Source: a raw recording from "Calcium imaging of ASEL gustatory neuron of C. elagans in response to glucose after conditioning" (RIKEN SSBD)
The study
Adult worms expressing the FRET calcium indicator YC2.60 in the taste neuron ASEL are kept overnight on NaCl-free plates with or without 100 mM glucose, then held in a microfluidic device while glucose at the nose is changed. Groups are naive wild type, conditioned wild type and conditioned unc-13(e51), a mutant defective in synaptic transmission.

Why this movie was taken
It is one of several naive wild-type (control) recordings, made for comparison with the conditioned groups. Three panels show the same head: CFP, YFP (shared grey scale) and YFP/CFP ratio, from blue (1.3 or less, lower calcium) to red (3.1 or more, higher calcium), with brightness following total fluorescence. 241 frames, about 0.545 s apart, 0 to 131 s; 0.4 µm per pixel. Glucose starts at 15 mM, drops to 0 mM at about frame 101 (55 s) and returns to 15 mM at about frame 201 (109 s); switch times are inferred from the protocol. Images are background-subtracted and smoothed, without motion, bleaching or bleed-through correction. Movement and focus change brightness; colour at dim edges or in autofluorescent tissue is not a calcium readout.

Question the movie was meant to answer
Does ASEL calcium change when glucose is removed or returned in a naive worm, and if so when and in which direction?

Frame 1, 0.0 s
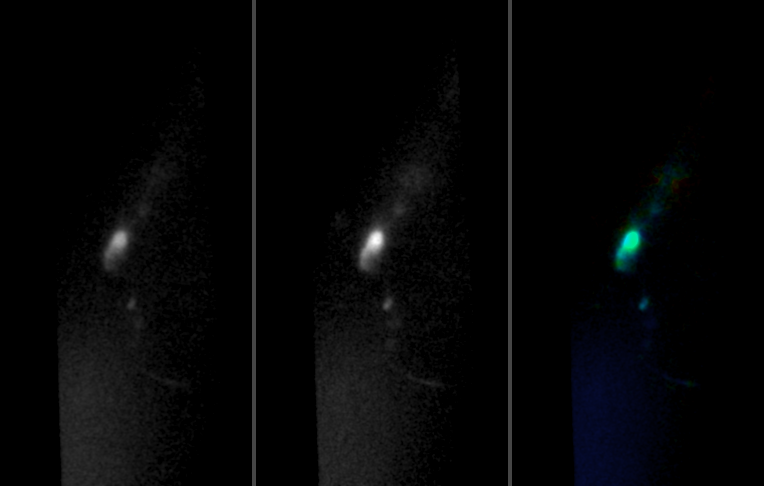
ASEL, the left ASE taste neuron of the worm's head, sends a dendrite to the nose, where its sensory cilium samples the fluid outside, and an axon into the nerve ring, where it signals to interneurons. From other work, ASEL is an "ON" cell for salt: a rise in NaCl acts through receptor guanylyl cyclases and cGMP, opens the TAX-2/TAX-4 channels, depolarises the cell and lets calcium in. How it would sense glucose is less clear. YC2.60 reports the calcium: when its calmodulin part binds calcium, CFP passes more energy to YFP, so YFP rises, CFP falls and the ratio climbs. The experiment asks whether removing or restoring glucose moves calcium in a worm not conditioned with glucose.

Here the worm sits in 15 mM glucose, before any switch. The ASEL cell body is the brightest structure in both channels, and its ratio lies in the lower-middle of the scale, so calcium appears moderate, a baseline that one frame cannot show to be steady. A faint trail toward the tapering nose is probably the dendrite, and the small spot and thin curved strand behind the soma are possibly parts of its axon. The broad low-ratio haze farther back is probably autofluorescent tissue, so it says nothing about calcium.

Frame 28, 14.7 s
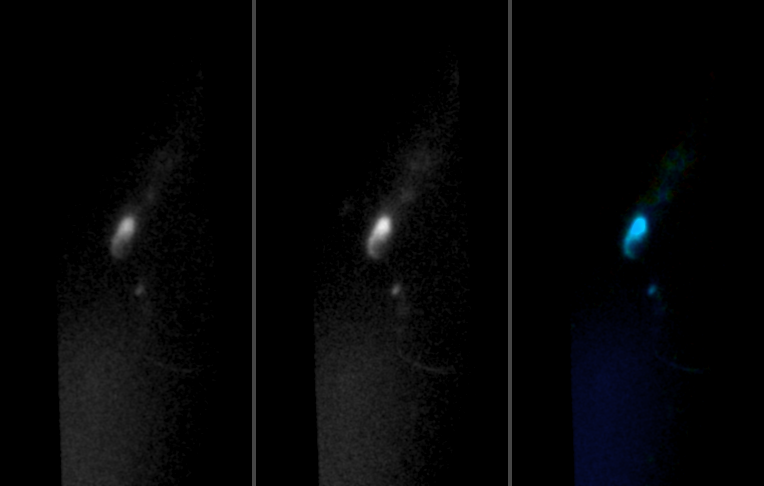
ASEL's calcium probably settles from a slightly raised level to a lower one while glucose is still constant at 15 mM. The soma's YC2.60 ratio holds near 1.9 to 2 s, falls to about 1.7 between roughly 2 and 8 s, then stays nearly level to 14.7 s. The small spot behind the soma, possibly axon, also drops early, so the decline does not seem confined to the cell body.

CFP in the soma rises by about 7% as YFP falls by about 6%, as loss of FRET would produce, so bleaching of YFP alone cannot explain the fall. Since no glucose switch has occurred, this is not a glucose response. ASEL may be recovering from earlier activity or from the start of illumination, as calcium entry slows and pumps clear the ion. The head slips back briefly near 7 s and shifts noseward by 14.7 s, but most of the drop comes outside these movements and the channels change in opposite directions, so movement does not explain it. The later level is the better baseline for the 55 s switch.

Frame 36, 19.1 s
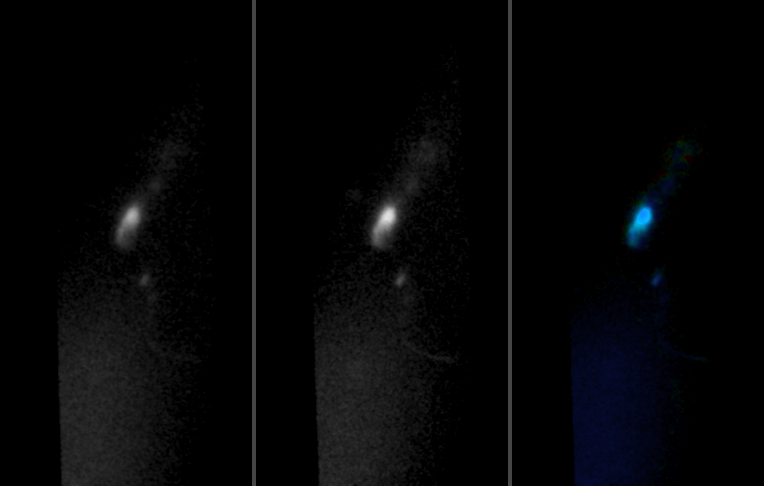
ASEL's calcium probably continues to ease downward while glucose stays at 15 mM. Between 14.7 and 19.1 s the soma's YC2.60 ratio slips a little lower. The spot behind it, possibly axon, drops more clearly, mostly around 16.4 to 16.9 s, and stays low. The 14.7 s level was therefore not yet a settled baseline, as my earlier note suggested.

With no glucose switch, this looks like slow relaxation rather than a taste response. Calcium influx may be waning, with pumps and exchangers clearing the ion. A thin process would be expected to clear calcium faster than the soma because it has more membrane per volume, but the spot is dim and its ratio less reliable. The soma, spot and curved strand shift together toward the nose, so the worm is moving its head slightly. Both channels look somewhat dimmer in the soma, without a clear opposite change in CFP, so focus change or faster YFP bleaching could account for some or all of this small decline.

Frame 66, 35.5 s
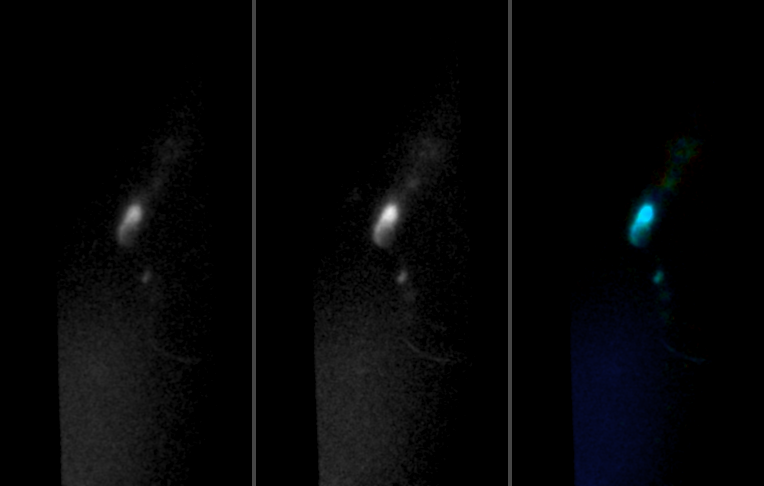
ASEL's calcium probably rises without any glucose switch. The soma's YC2.60 ratio drifts down until about 24.6 s and stays flat and low, near 1.6, until 34.4 s. It then climbs to about 1.7 within roughly 1 s, so that by 35.5 s it is above its 19.1 s level. The spot behind the soma, possibly axon, also ends higher. Its ratio flickers by about as much between single frames throughout the low period, so its smaller ups and downs while the soma stays level are not evidence of separate calcium entry.

By 35.5 s CFP in the soma is slightly dimmer while YFP is brighter, as more FRET would produce. The worm's small head movements do not track the rise. Irreversible bleaching cannot explain the recovery, so my earlier picture of slow relaxation toward rest now looks too simple: the baseline fluctuates. The abrupt onset fits spontaneous depolarisation opening voltage-gated calcium channels, which ASEL uses to amplify salt signals (PMC6401061); input from other neurons could also drive it. Any response at 55 s must exceed these swings.

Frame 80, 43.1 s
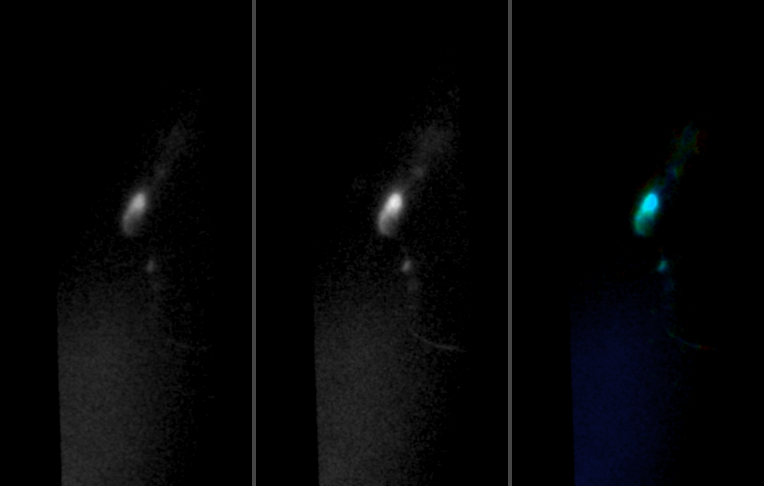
ASEL's calcium falls and rises again while glucose stays at 15 mM. The soma's YC2.60 ratio slips from about 1.73 at 35.5 s to a low of about 1.6 near 40.4 s, lifts slightly by 42.0 s, then climbs quickly to about 1.77 by 43.1 s, a little above where it began. The spot behind it, possibly axon, falls and recovers over the same period. Its low value at 38.2 s lasts a single frame and does not show that it leads the soma. This shared dip supports a cell-wide fluctuation, with extrusion outpacing entry and then renewed influx, perhaps through voltage-gated channels.

The head shifts noseward between 42.0 and 43.1 s, during the final rise. However, CFP dims while YFP brightens slightly, and the front and rear of the soma rise together, so a real calcium increase is likelier than a focus or alignment effect. Movement-related neural activity reaching ASEL remains possible. The baseline is therefore unsettled about 12 s before glucose removal.

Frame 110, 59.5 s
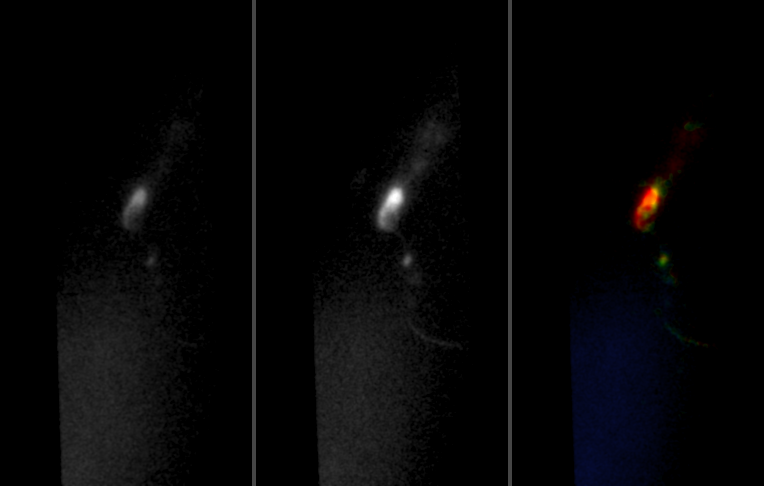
ASEL takes up a large amount of calcium around the time glucose is removed, far more than in any earlier fluctuation. The soma's YC2.60 ratio settles near 1.7 from about 47 s, rises modestly by 54.0 s, then jumps from about 1.9 to 3.0 between 54.6 and 56.2 s. CFP dims by about a third while YFP brightens, the opposite change expected from more FRET, and the haze behind stays unchanged, so movement or bleaching cannot explain it. The spot, curved strand and probable dendrite also rise, suggesting cell-wide depolarisation and entry through voltage-gated channels. At 59.5 s the soma remains high with slight easing, and the spot is flickering without a clear fall of its own.

The response is opposite in direction to ASEL's known salt-ON response. The modest 54.0 s rise comes just before the inferred 55 s switch, and may be another small swing or an imprecise switch time. The steep part is different: three other naive worms show it within about 1 s of the same moment, so the switch is very probably its cause. Flow or osmotic change at the switch could still contribute. A conditioned unc-13 worm also surges, so synaptic input is probably not required, at least after conditioning.

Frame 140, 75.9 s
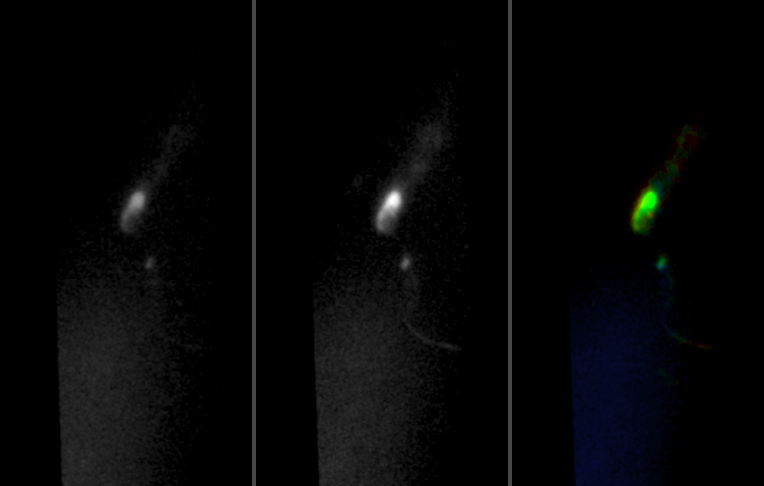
ASEL clears more than half of its calcium load while glucose is still absent, so the surge is partly transient. The soma's YC2.60 ratio falls from about 3.0 to 2.55 by 65 s and to about 2.2 by 72 s, then lifts slightly and levels off near 2.3. That is clearly above the pre-switch level of about 1.7, so roughly 40% of the rise remains. CFP in the soma recovers by about a fifth while YFP falls, as a loss of FRET would produce, and the soma stays nearly in place, so movement is an unlikely cause.

The spot behind the soma reaches low values by about 65 s, ahead of the soma, then wavers. Over the surge and its decay it leads the soma by about 1 s, fitting faster calcium exchange in a thin process. The decelerating fall suggests that entry has partly waned while pumps and exchangers remove calcium. YC2.60 binds calcium tightly, so the true decline may be faster.

If glucose removal was the trigger, ASEL appears to signal the change strongly and the continued absence more weakly, perhaps through adaptation of cGMP signalling or channel inactivation.

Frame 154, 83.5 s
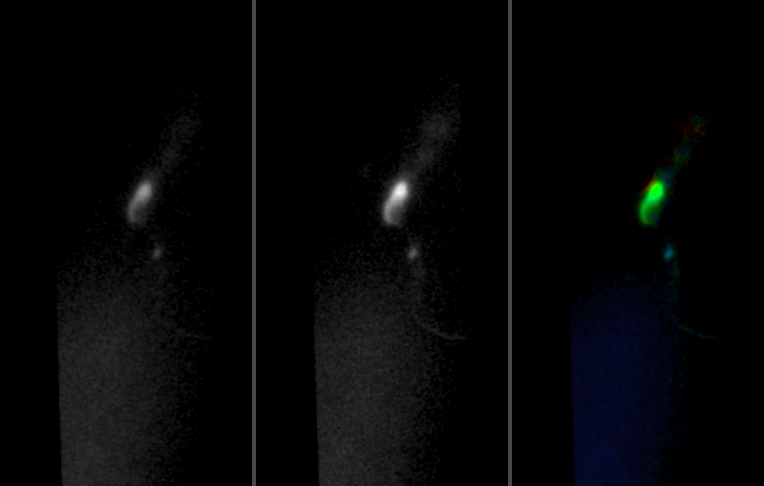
ASEL stays close to the plateau it reached after the surge, with at most a slight further loss of calcium while glucose is absent. The soma's YC2.60 ratio remains near mid-scale and ends only a little lower at 83.5 s. Most of that easing is in the rear of the soma and along its edge, where head movement and imperfect channel alignment matter most. The head slips back by 78.6 s and then moves noseward, and CFP shows no clear rise, so the small decline is uncertain.

The spot behind the soma, possibly axon, dips by 78.6 s, lifts briefly at 82.4 s and is low again at 83.5 s. The soma does not follow, so this may be noise in a dim process or small local calcium fluctuations.

Nearly balanced entry and extrusion would produce such a plateau, as would slow calcium release from the tight-binding indicator. No second surge has appeared, so the large rise near 55 s still stands out, which favours, but does not prove, a response to glucose removal.

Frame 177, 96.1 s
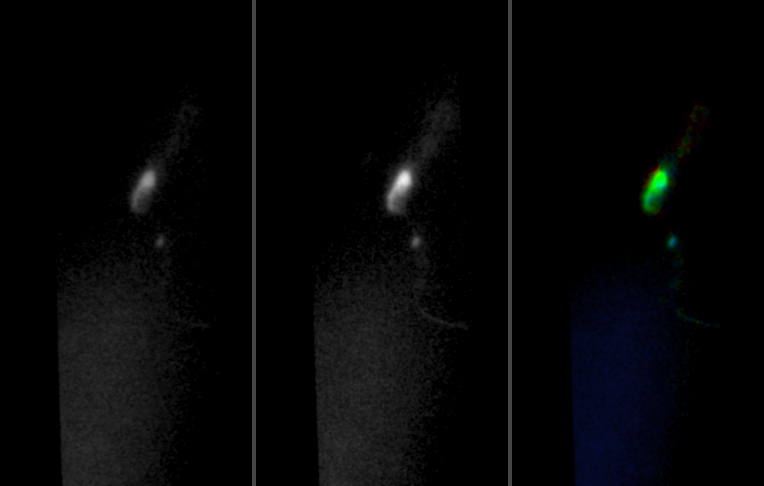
ASEL's calcium falls and then rises again while glucose stays absent. The soma's YC2.60 ratio drops from about 2.15 after 84 s to a low of about 1.85 at 88 to 90 s, turns sharply upward at 90.6 s, and is back near its 83.5 s level by about 93 s, where it stays. The spot behind it, possibly axon, reaches its low by about 86 s, some 2 s before the soma, and rises with the soma from 90.6 s, fitting faster clearance in a thin process. Its lower value at 96.1 s is within its noise.

The soma hardly moves during the rebound, and CFP falls by about 7% as YFP rises by about 6%, so this is renewed calcium entry rather than a movement effect. The further fall argues against my suggestion that slow calcium release from the indicator held the plateau.

With no switch in this interval, spontaneous activity or input from other neurons probably drives the swing. It is much smaller than the surge near 55 s, and even its low stays above the pre-removal level, but it shows that ASEL remains unsettled before glucose returns.

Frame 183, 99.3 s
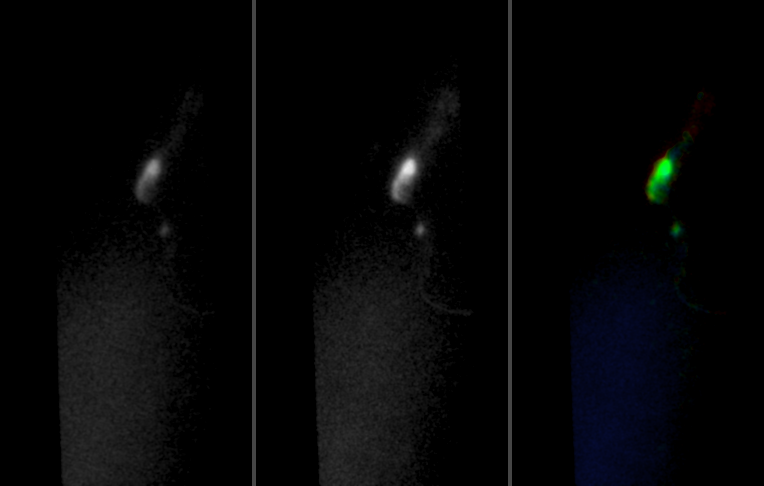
ASEL holds its calcium plateau while glucose is still absent and the worm pushes its head noseward. The soma's YC2.60 ratio stays near 2.15 with no change beyond frame-to-frame variation. The spot behind it, possibly axon, has a lower ratio through 97.7 s and a higher one from 98.2 to 99.3 s, but this only brings it back to the level it had around 92 to 95 s. It could be a small calcium entry, which would show more readily in a thin process than in the soma, or simply noise in so dim a structure.

The head moves noseward mainly before 98 s, then stays almost still while the spot holds its higher ratio, so motion during an exposure is an unlikely cause. A lasting change in focus could still matter, since CFP dims more than YFP during the push.

Glucose return is not expected until about 109 s, so this steady level is the one against which to judge it. The soma's maintained ratio also makes the 96.1 s value more credible.

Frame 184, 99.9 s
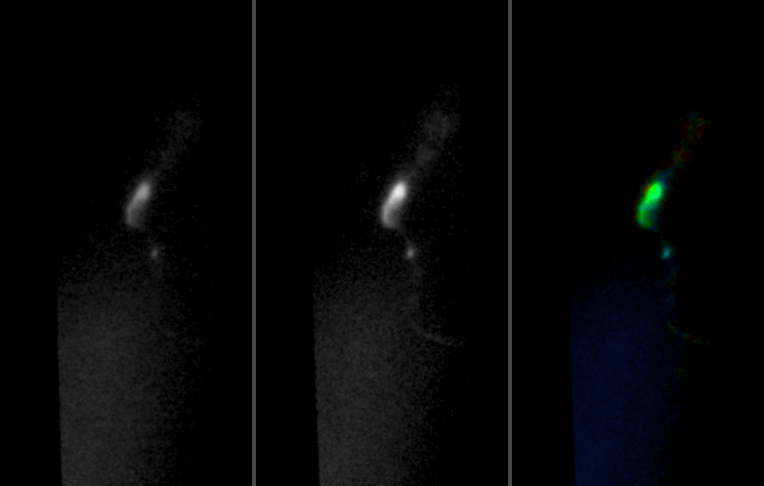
The worm pulls its head back abruptly, while calcium in the ASEL cell body shows no clear change and glucose is still absent. The soma, the spot behind it and the curved strand all shift away from the nose together, the soma by roughly half its length within one frame. Head and neck muscle contraction probably drives this.

The front of the soma keeps its mid-scale YC2.60 ratio, and its rear looks slightly lower. The spot, possibly axon, drops more clearly, ending its higher values since 98.2 s. In the soma both channels brighten slightly, CFP more than YFP, and in the spot CFP brightens while YFP hardly changes. Calcium loss would instead lower YFP as CFP rises, so a change of focus or uneven registration of the two channels as the head moves is likelier than rapid clearance from a thin process.

The spot's higher ratio lasted only about 1 s between two head movements, so the case for calcium entry there is weak. Glucose return is still about 9 s away, so this is not a response to it.

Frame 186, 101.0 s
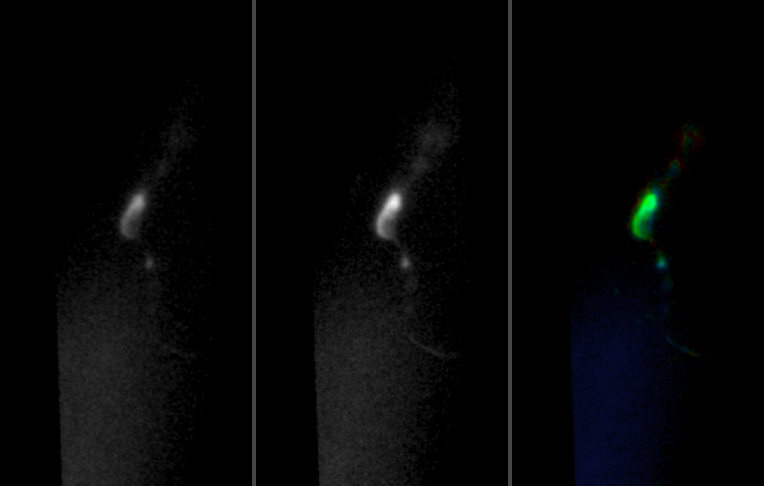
The worm goes on pulling its head back but is slowing, while calcium in the ASEL cell body holds steady and glucose is still absent. The soma, the spot behind it and the curved strand move together, by about a quarter of the soma's length in all and mostly before 100.4 s, so muscle contraction is probably carrying the whole head rather than ASEL changing shape.

The front of the soma keeps its mid-scale YC2.60 ratio, and the rear looks more like the front as the movement slows. The lower rear ratio at 99.9 s was therefore probably a movement effect rather than local calcium loss. The spot, possibly axon, stays low throughout, which makes a real end to its brief rise somewhat likelier, though a lasting focus change would look the same.

The retraction brings no clear calcium change in the soma, so head movement does not necessarily excite ASEL. The soma's level here gives a reference for the expected glucose return, about 8 s away.

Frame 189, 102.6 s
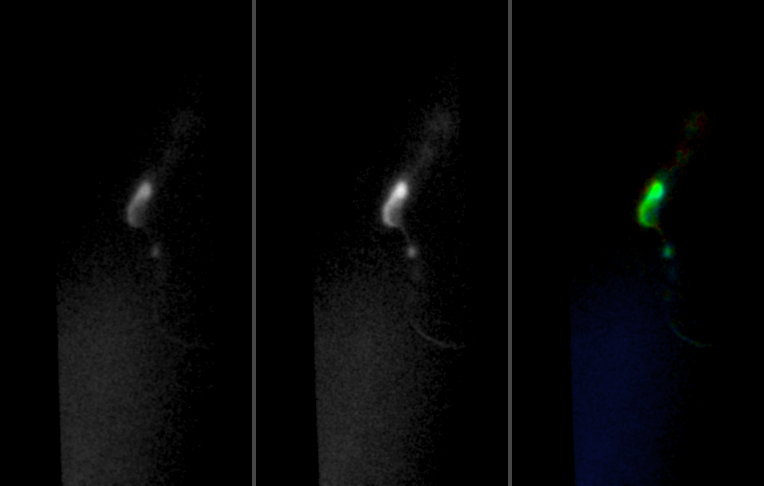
The worm reverses its head movement and begins to push forward again, while calcium in the ASEL cell body stays near its plateau and glucose is still absent. The soma, the spot behind it and the curved strand hold nearly still until 101.5 s, then move together toward the nose by about a quarter of the soma's length by 102.6 s, as a switch in muscle contraction would produce.

The soma's YC2.60 ratio remains mid-scale. Its front looks marginally lower at the end, but this is within frame-to-frame variation and coincides with the movement. The spot, possibly axon, has a slightly higher ratio by 101.5 s, before the head moves, and keeps it to 102.6 s. That could be a small calcium entry into a thin process, though recovery from a focus change after the retraction is as likely in so dim a structure.

Neither retraction nor this advance clearly shifts soma calcium, further weakening the idea that head movement drives ASEL's larger swings.

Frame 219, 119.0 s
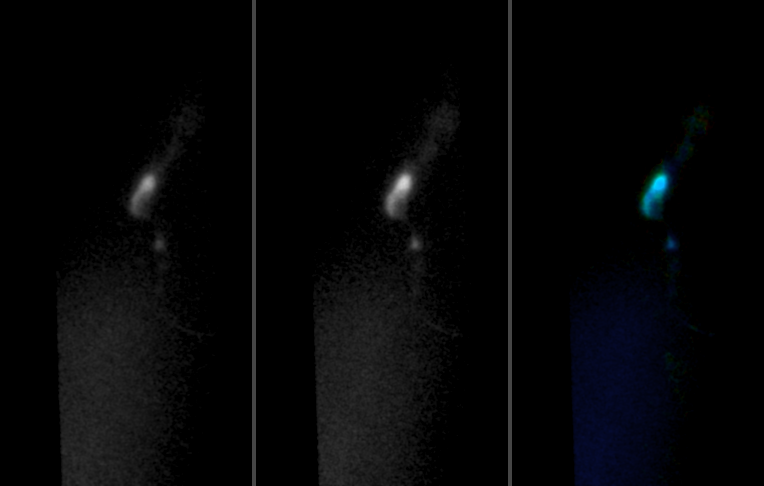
ASEL loses calcium across the expected return of glucose at about 109 s, with no surge like the one near 55 s. The soma's YC2.60 ratio slips from about 2.15 at 103 s to 1.92 by 108.1 s, rebounds briefly to about 2.05 at 108.6 to 109.7 s, then falls without another recovery to about 1.7 by 119.0 s. The spot behind it, possibly axon, shows a similar course, so the changes are probably cell-wide, the final fall with extrusion outpacing reduced entry.

During that fall CFP in the soma rises as YFP dims, as loss of FRET would produce, so YFP bleaching alone cannot explain it. The soma moves noseward mainly before 105.3 s, so movement does not explain it either.

The fall is opposite to the rise near glucose removal, as expected if glucose suppresses ASEL, perhaps by closing cGMP-gated channels. The decline before the inferred switch resembles the spontaneous trough near 88 s and was already reversing, so only the fall after about 110 s can belong to glucose. Two of three other naive worms also start to fall within a few seconds of the return, and the third falls through it, which makes glucose a probable cause.

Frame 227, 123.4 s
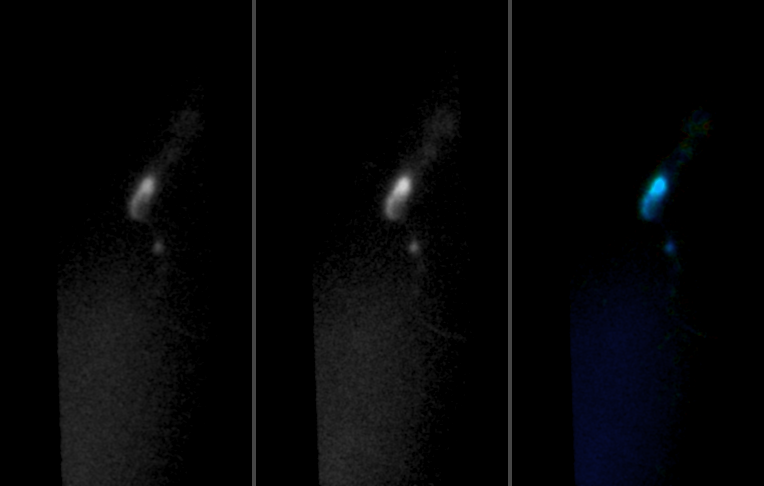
ASEL keeps losing a little calcium from its cell body about 10 to 14 s after the expected return of glucose, with extrusion still slightly ahead of entry. The soma's YC2.60 ratio slips gradually from about 1.70 at 119.0 s to 1.64 at 123.4 s, front and rear alike. The step is small, and the accompanying rise in CFP and fall in YFP are only a few per cent, so focus could contribute. The slight backward shift of the soma and spot comes mainly at the end, after most of the decline.

The spot behind the soma, possibly axon, stays low. Its lowest value near 120.6 s and its higher one near 121.7 s each last a single frame, so they show no separate calcium change there.

The continuing low fits suppression by glucose. A spontaneous trough is not excluded, but this one has already outlasted the roughly 6 s dip near 88 s and gone lower, which favours a glucose contribution.

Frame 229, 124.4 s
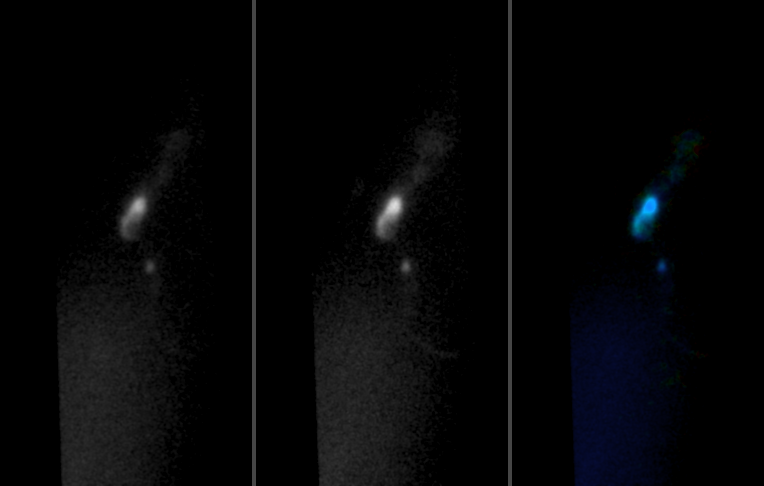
The worm pulls its head back, while ASEL stays in its low-calcium state about 15 s after the expected return of glucose. The soma, the spot behind it and the curved strand shift together away from the nose at a roughly steady pace, by about half the soma's length in all, so body muscle is probably carrying the whole head.

The front of the soma has a slightly lower YC2.60 ratio at 124.4 s, whereas its rear looks the same or marginally higher. CFP and YFP brighten together, which points to a change of focus rather than of FRET, and imperfect channel alignment during movement could produce such a front-to-rear difference, so local calcium loss is not established. The spot, possibly axon, stays low.

As with the retraction near 100 s, this movement brings no clear calcium surge. The persisting low is what suppression by glucose would produce, though a prolonged spontaneous trough would look the same in this worm alone.

